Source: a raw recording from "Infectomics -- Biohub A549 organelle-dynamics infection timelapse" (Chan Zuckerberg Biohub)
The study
Live A549 human lung adenocarcinoma cells carrying fluorescent reporters are filmed over time on Mantis, a combined label-free and light-sheet microscope. With this marker pair, 81 fields were filmed in each of three wells: uninfected control (B2), Dengue virus at MOI 5 (B3) and Zika virus at MOI 5 (B4).

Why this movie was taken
It is one field of the Dengue well in a systematic collection, not chosen for what it shows, so it may be uneventful. Left panel: fluorescence, green = CAAX-mScarlet (plasma membrane), magenta = H2B-IFP (nucleus). Right panel: label-free phase of the same field, one plane. There are 11 frames, 120 min apart, from 5 to 25 h after infection (taking the archive's 'hours post perturbation' as the first frame); 0.260 µm per pixel. Fluorescence is a projection that may not span the cells' whole depth, shown at gamma 0.7 with fixed contrast; the brightest parts can saturate. Bleaching, drift and focus are uncorrected. No channel reports which cells are infected. Fields of one well can overlap and are not independent replicates.

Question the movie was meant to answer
What, if anything, changes in the shape, membrane, nuclei, label-free texture and number of cells in a Dengue-exposed well over this period?

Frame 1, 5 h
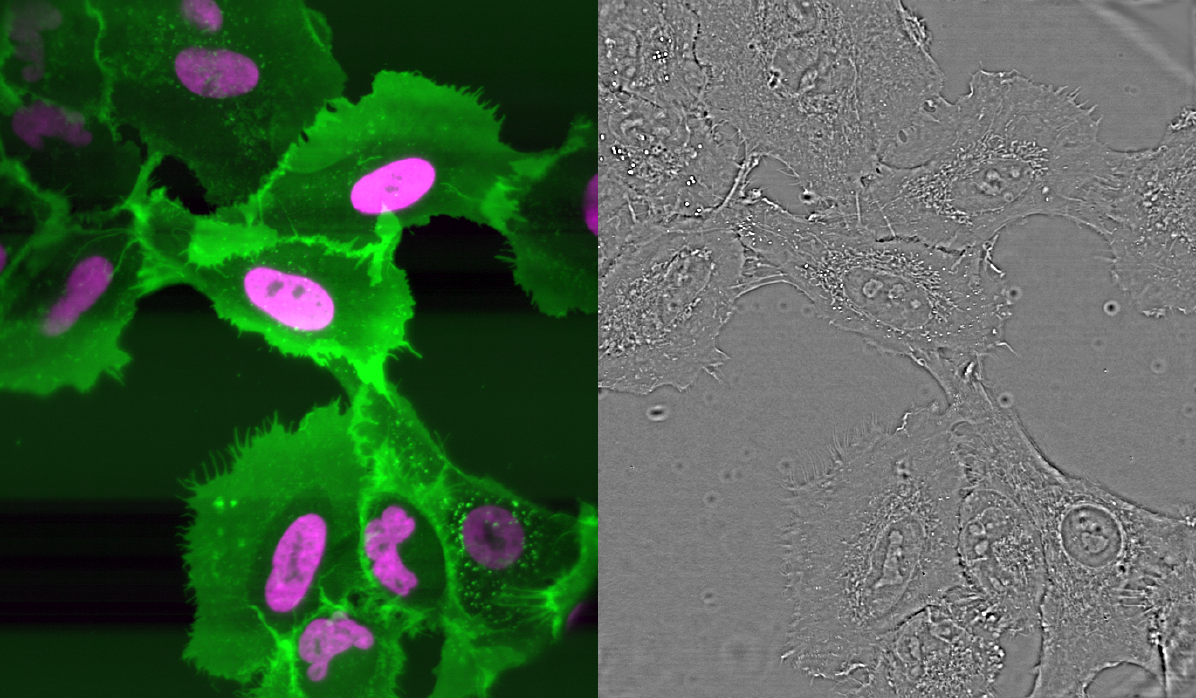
These A549 cells are lung-derived epithelial cancer cells that spread flat on the substrate, crawl, touch their neighbours and divide. CAAX-mScarlet is held by a lipid anchor on the inner face of the plasma membrane and on some internal vesicles, while H2B-IFP is built into chromatin. From other work, Dengue enters by endocytosis and copies its RNA on remodelled ER membranes in the cytoplasm. At 5 h infected cells would probably be in early translation and replication, with little damage expected yet, and neither marker shows which cells are infected.

The cells look healthy and adherent. They form a loose, subconfluent network, with broad lamellae fringed by filopodia or retraction fibres, and CAAX signal is strongest where neighbours' membranes meet or overlap. All the clearly visible nuclei are in interphase, with smooth chromatin and H2B-poor nucleoli, and phase shows granular organelles, probably mitochondria, lysosomes and lipid droplets, packed around them. No cell is rounded, blebbing or dividing.

Cells already differ: two in the lower cluster have deeply lobed nuclei, and their neighbour has a round, H2B-dim nucleus and many CAAX-positive puncta, probably endosomes. Such variety is common in aneuploid A549 cells, so it is a baseline, not evidence of infection.

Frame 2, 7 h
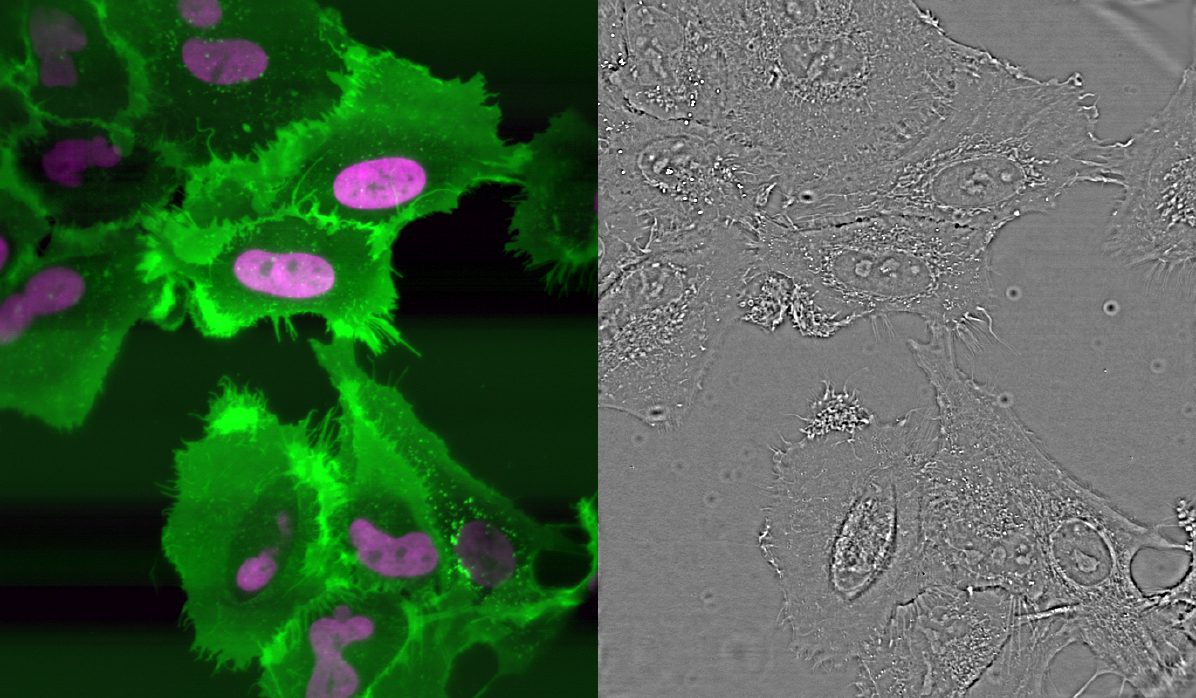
The cells are remodelling their contacts and crawling, behaviour expected of healthy A549 cells. The central cell has largely let go of the lower cluster: the thick CAAX-rich junction has thinned to a small contact beside straight spikes, probably retraction fibres left by a withdrawing edge. Its opposite end, and the top of the lower-left cell, now carry CAAX-bright, phase-rough patches, probably membrane folded into ruffles as the edge pulls back or lifts. The upper cells have closed the gap between them, while contact with the right-hand neighbour has narrowed to strands.

The lower-left cell's H2B signal has shrunk to two patches, yet phase shows a complete, unusually granular, sharply outlined nucleus. Part of it probably lies outside the fluorescence projection; early chromatin condensation is possible, but the cell remains flat. H2B also looks dimmer in the central nuclei, which could reflect bleaching or depth. No cell has visibly divided or died, and nothing here points specifically to Dengue.

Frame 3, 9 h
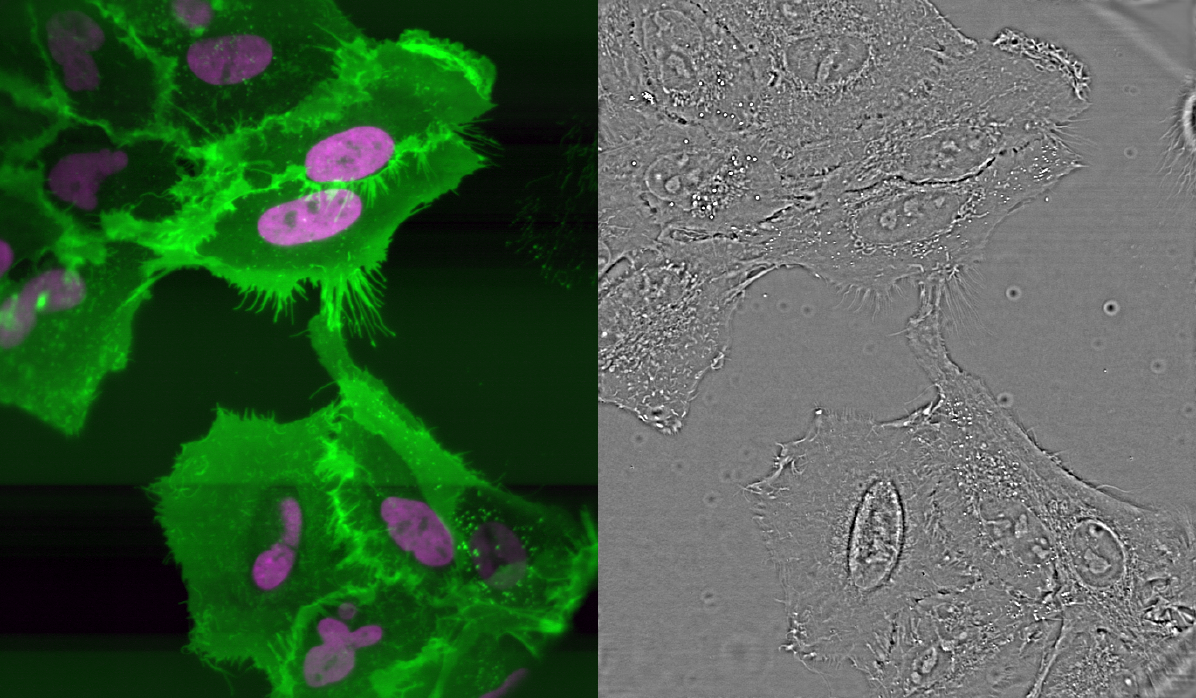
The central cell is crawling up and away from the lower cluster. Its nucleus has moved with it, and its trailing margin is now a fan of long straight fibres, supporting the earlier reading of retraction fibres: membrane tubes still anchored where the edge was attached. The lower cluster's thin process still reaches these fibres, so contact persists. The central cell also presses closer to its upper neighbour, whose CAAX-positive fingers probably overlap its nucleus. That neighbour now has a folded, ruffling outer edge.

The right-hand neighbour has withdrawn, leaving faint fibres and puncta where its lamella lay. Phase shows a thick, refractile margin at the field edge, so it is probably rounding up; mitosis, detachment and death cannot be told apart here.

The lower-left cell's ruffled patch has resolved into a flat lamella. Its H2B patches now form one comma inside an intact phase outline, weakening the condensation idea. Nothing here points specifically to Dengue.

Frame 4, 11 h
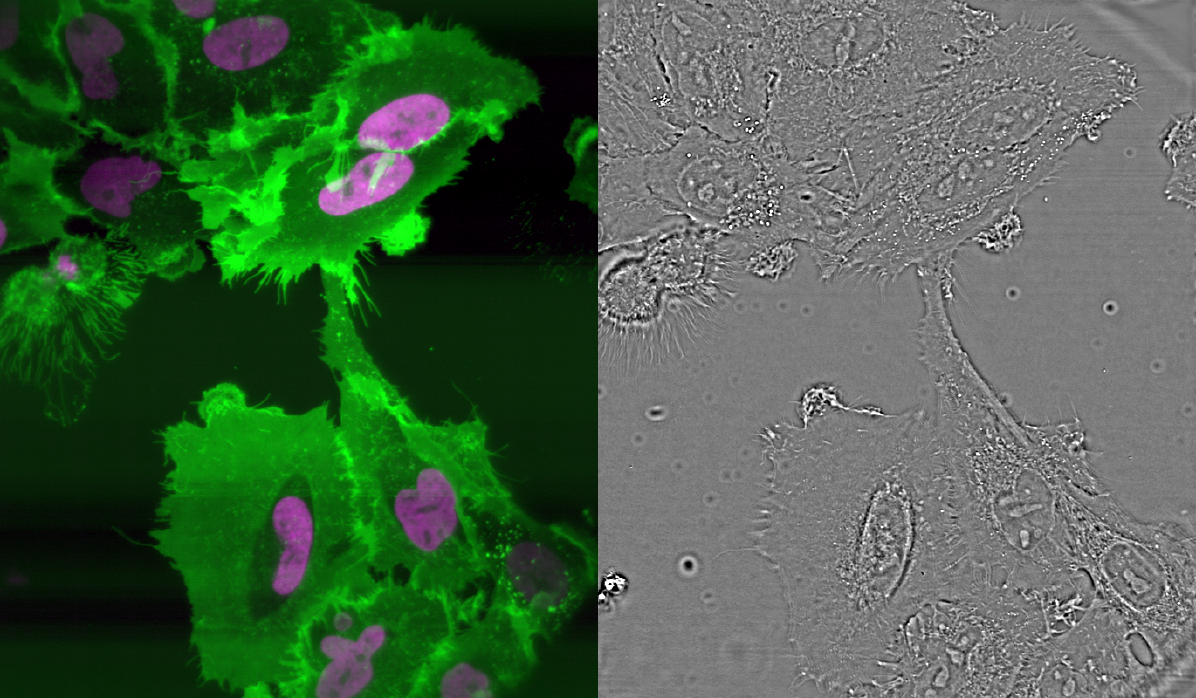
The cell at the left edge has rounded up, the clearest single-cell change so far, and is probably dividing. At 9 h it was flat with lobed H2B; now its body is thick, refractile and pinched into two lobes in phase, and CAAX-positive retraction fibres radiate over the ground its lamella covered. Its visible H2B is a compact, bright patch of about 60 µm², against about 270 µm² at 9 h. Condensed chromatin in a tethered, two-lobed body would fit late mitosis or cytokinesis. Only one H2B mass lies clearly in the projection, however, so no sister set is resolved, and early death or two rounded neighbours could look similar.

The other cells remain active. The upper cell's folded edge has flattened into a broad advancing lamella, and its CAAX-rich fingers reach further across the central nucleus. New compact ruffles stand on the central and lower-left cells. The right-hand neighbour has a ruffled edge back in view, so lasting detachment looks less likely. The lower-left nucleus now shows a continuous H2B bean, arguing against condensation. None of this identifies Dengue infection.

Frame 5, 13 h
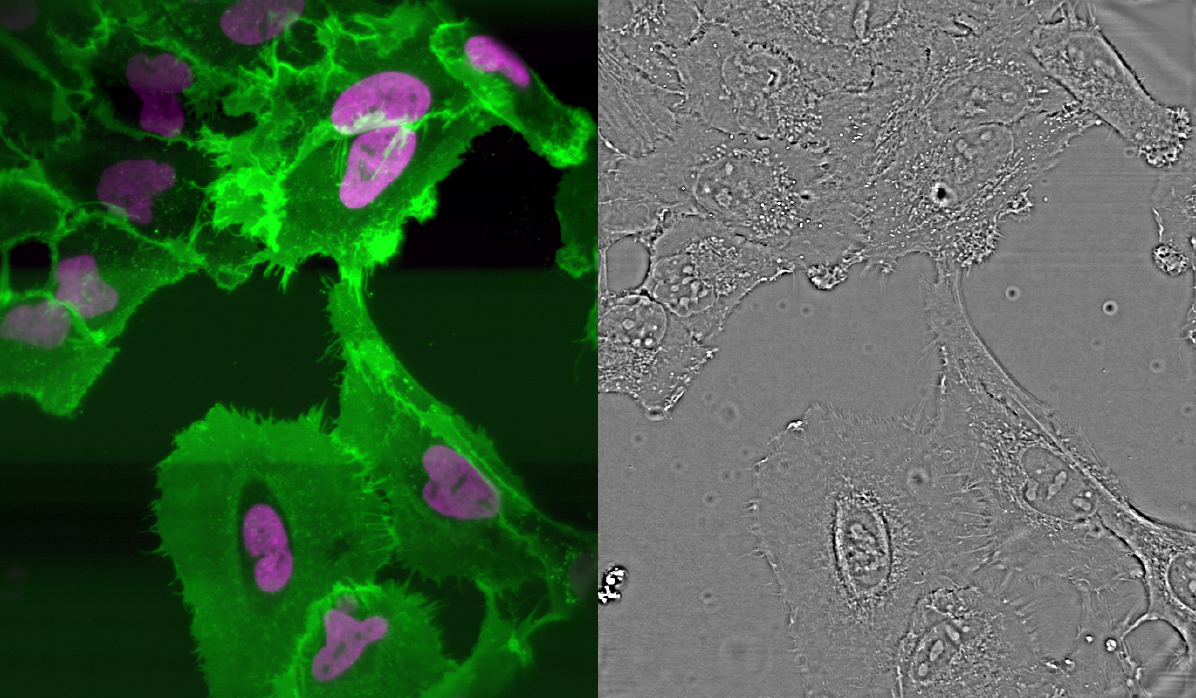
The rounded left-edge cell has probably divided. Where its two-lobed body stood at 11 h, tethered by retraction fibres, two flat cells now lie side by side, one over each lobe's place, with similar, evenly filled H2B nuclei, nucleoli visible in phase and a CAAX-rich border between them. Daughters would use the old fibres as tracks to respread, and this supports mitosis over early death. Chromosome separation was never resolved, however, and a neighbour whose nucleus was just in view at the left edge could be one of the pair.

A narrow cell with a ruffled front has crawled in from above over ground the upper cell's lamella held, so cell number here also rises by migration. In the lower cluster, the H2B-dim, puncta-rich cell has withdrawn rightward, opening gaps and thin strands, while the bridge to the central cell persists. The lower-left cell's ruffle has flattened again. A refractile body beside the central nucleus may be a vacuole or overlying debris. Spreading and probable division argue against widespread damage so far, but not against infection.

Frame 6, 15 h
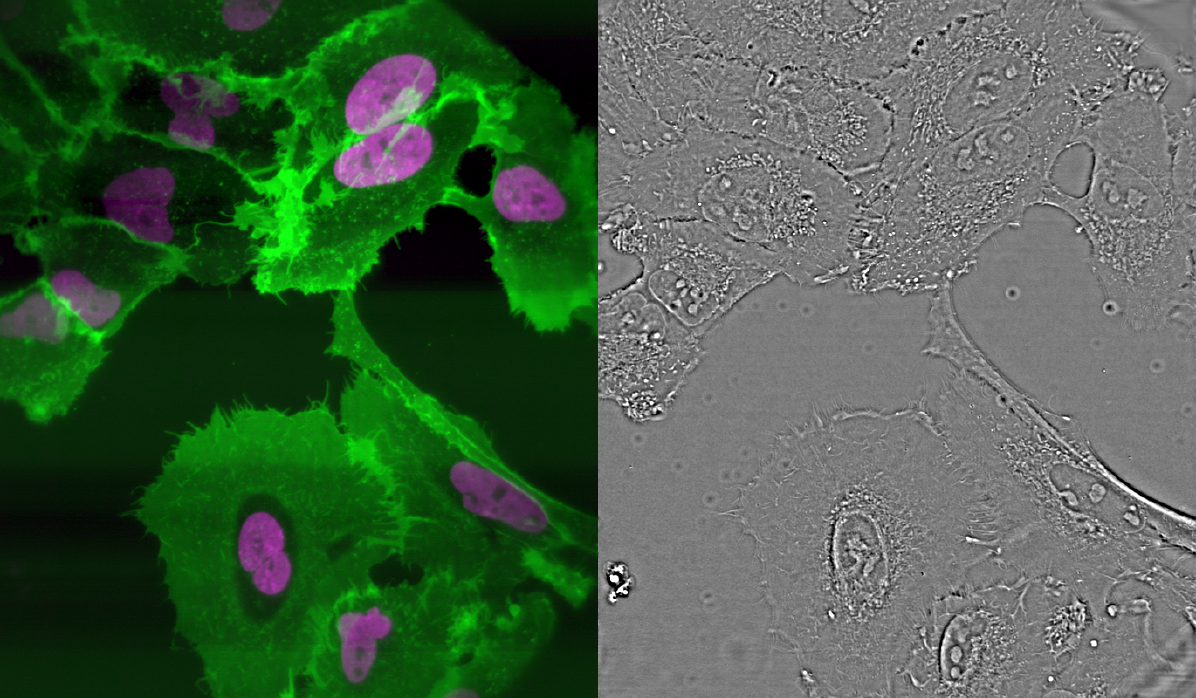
The narrow newcomer has switched from crawling to spreading. Its ruffled front has opened into a broad, thin lamella with a smooth, phase-flat leading edge, and its nucleus has moved forward and rounded, probably because a flattening cell squeezes it less from the sides. It now touches the central cell at two places, leaving a small pore between them, much as epithelial cells seal a gap.

The central cell's nucleus has turned from upright to nearly horizontal, and its compact ruffles have flattened into a straighter margin. The refractile body beside that nucleus is gone, so it was transient, whether a vacuole or debris. The bridge from the lower cluster is thinner but intact. It probably belongs to the puncta-rich cell, whose nucleus has now left the view. The broad cell lying along the bridge, the one with a lobed nucleus at 5 h, has a nucleus drawn out parallel to it, probably under the same tension.

The probable daughters remain flat with interphase nuclei. One upper-left cell has a denser cluster of granules beside its nucleus; Dengue does remodel perinuclear membranes, but lysosomes or lipid droplets could look the same. No cell visibly died.

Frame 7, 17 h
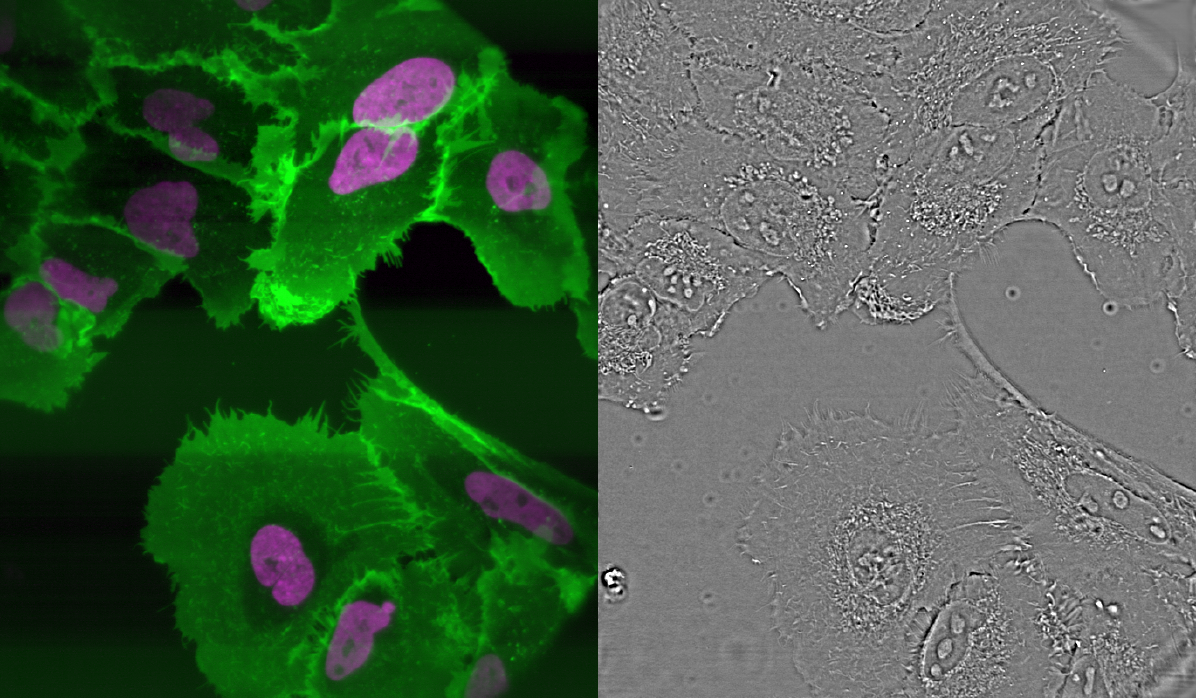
The newcomer and central cell have sealed the gap between them. The pore seen at 15 h is gone, replaced by a continuous CAAX-rich border with interlocking membrane fingers, probably overlapping protrusions maturing into a cell-cell junction. Another cell's lamella now appears to overlap the newcomer's nucleus from its outer side, so this cell is becoming enclosed by neighbours.

The central cell's free lower margin has folded into a compact, phase-rough ruffle, the same reversible behaviour seen earlier. Its nucleus has become teardrop-shaped, and granular organelles have gathered beside the tapered end. Cytoskeletal pulling and organelle repositioning could explain both; Dengue-related membrane remodelling is possible but cannot be distinguished. The bridge from the lower cluster has narrowed again yet still holds.

In the broad lower-left cell, organelles form a wider ring around a less sharply outlined nucleus, suggesting flattening. No visible cell has divided or died, so the well-spread state persists at 17 h.

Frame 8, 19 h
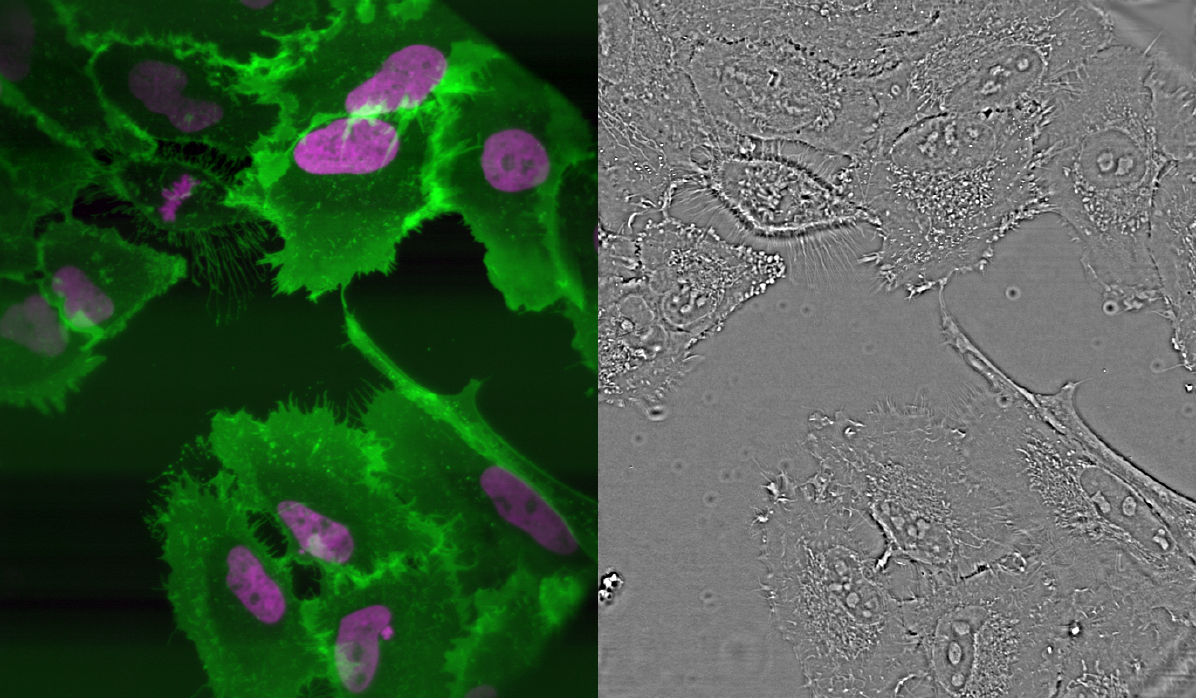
Cell division is now the main event. The central cell's left-hand neighbour, a resident of the upper-left group since the start, has entered mitosis: its interphase nucleus, about 300 µm² at 17 h, has condensed into a ragged H2B bar of about 75 µm², consistent with late prometaphase or metaphase. Its body has drawn in and become sharply refractile-edged, while CAAX-positive retraction fibres remain over the ground its lamella covered. This is probably the cell whose perinuclear granules were dense at 15 h, so those granules did not stop it cycling. The newcomer, on the central cell's other side, stays spread with a round interphase nucleus. This is the first resolved chromosome array, and it makes mitosis more plausible for the cell that rounded at 11 h.

The broad lower-left cell has probably completed division between frames. Two cells with similar interphase nuclei now share its former footprint, separated by fibre-crossed gaps. The organelle ring and softened nuclear outline at 17 h may therefore have preceded mitosis rather than shown flattening alone.

The central cell's ruffle has reopened into a lamella and its teardrop nucleus has become oval, so both were reversible. The bridge has thinned to a thread. Continued cycling argues against widespread damage, but cannot exclude infection.

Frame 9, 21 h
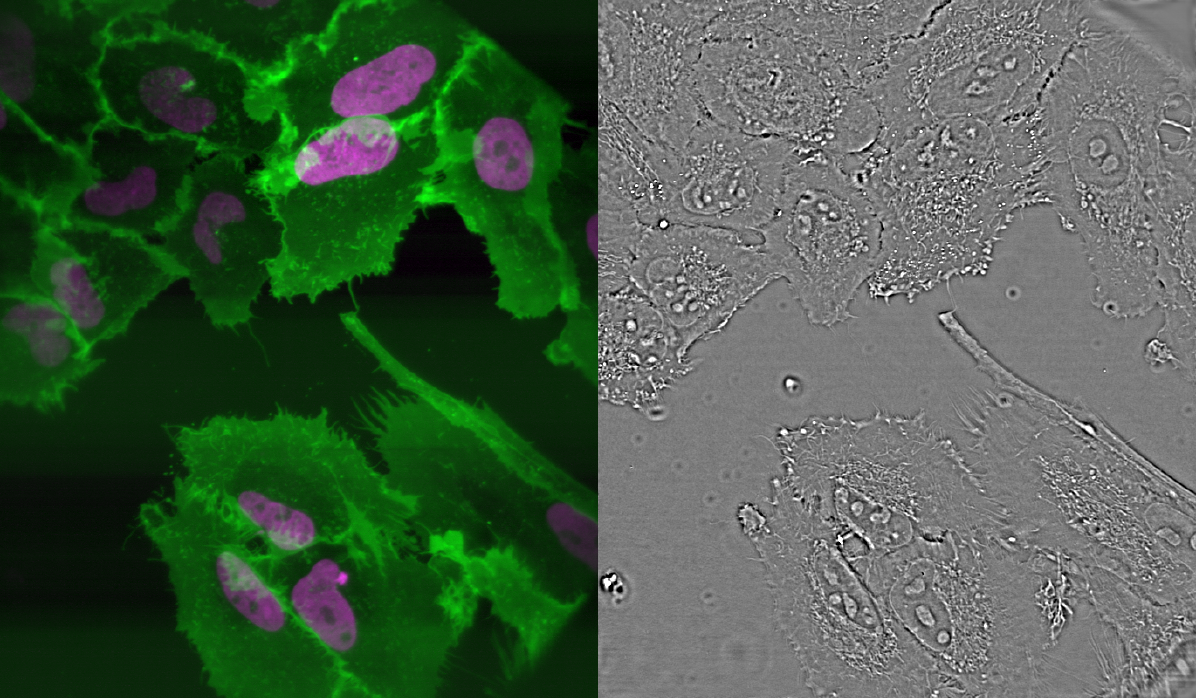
The mitosis seen at 19 h has finished, the best-supported division in this movie. Where the condensed chromosome bar lay, two flat cells now sit side by side with decondensed H2B nuclei of about 150 µm² each, half the mother's area, and nucleoli visible in phase. Chromosomes therefore separated and nuclear envelopes re-formed within two hours. Both nuclei are curved, a common early G1 shape, probably because chromatin re-forms around the centrosome region. The daughters have respread over the ground held by retraction fibres, as inferred for the earlier pairs.

The long process from the lower cluster now ends bluntly and has lost its side spur. Only a hair-thin thread from the central cell reaches its tip, so the bridge is nearly or already broken. The broad cell lying along the process is shifting toward the field edge, its nucleus displaced by roughly 14 µm. The lower-left pair has closed most of its gaps, and their lobed-nucleus neighbour has moved closer; its nucleus still carries a small H2B bud, possibly a nuclear bleb or micronucleus. Beyond it, ruffled CAAX-rich membrane marks a separate cell pushing in between the lower-left group and the broad cell. No cell has visibly died.

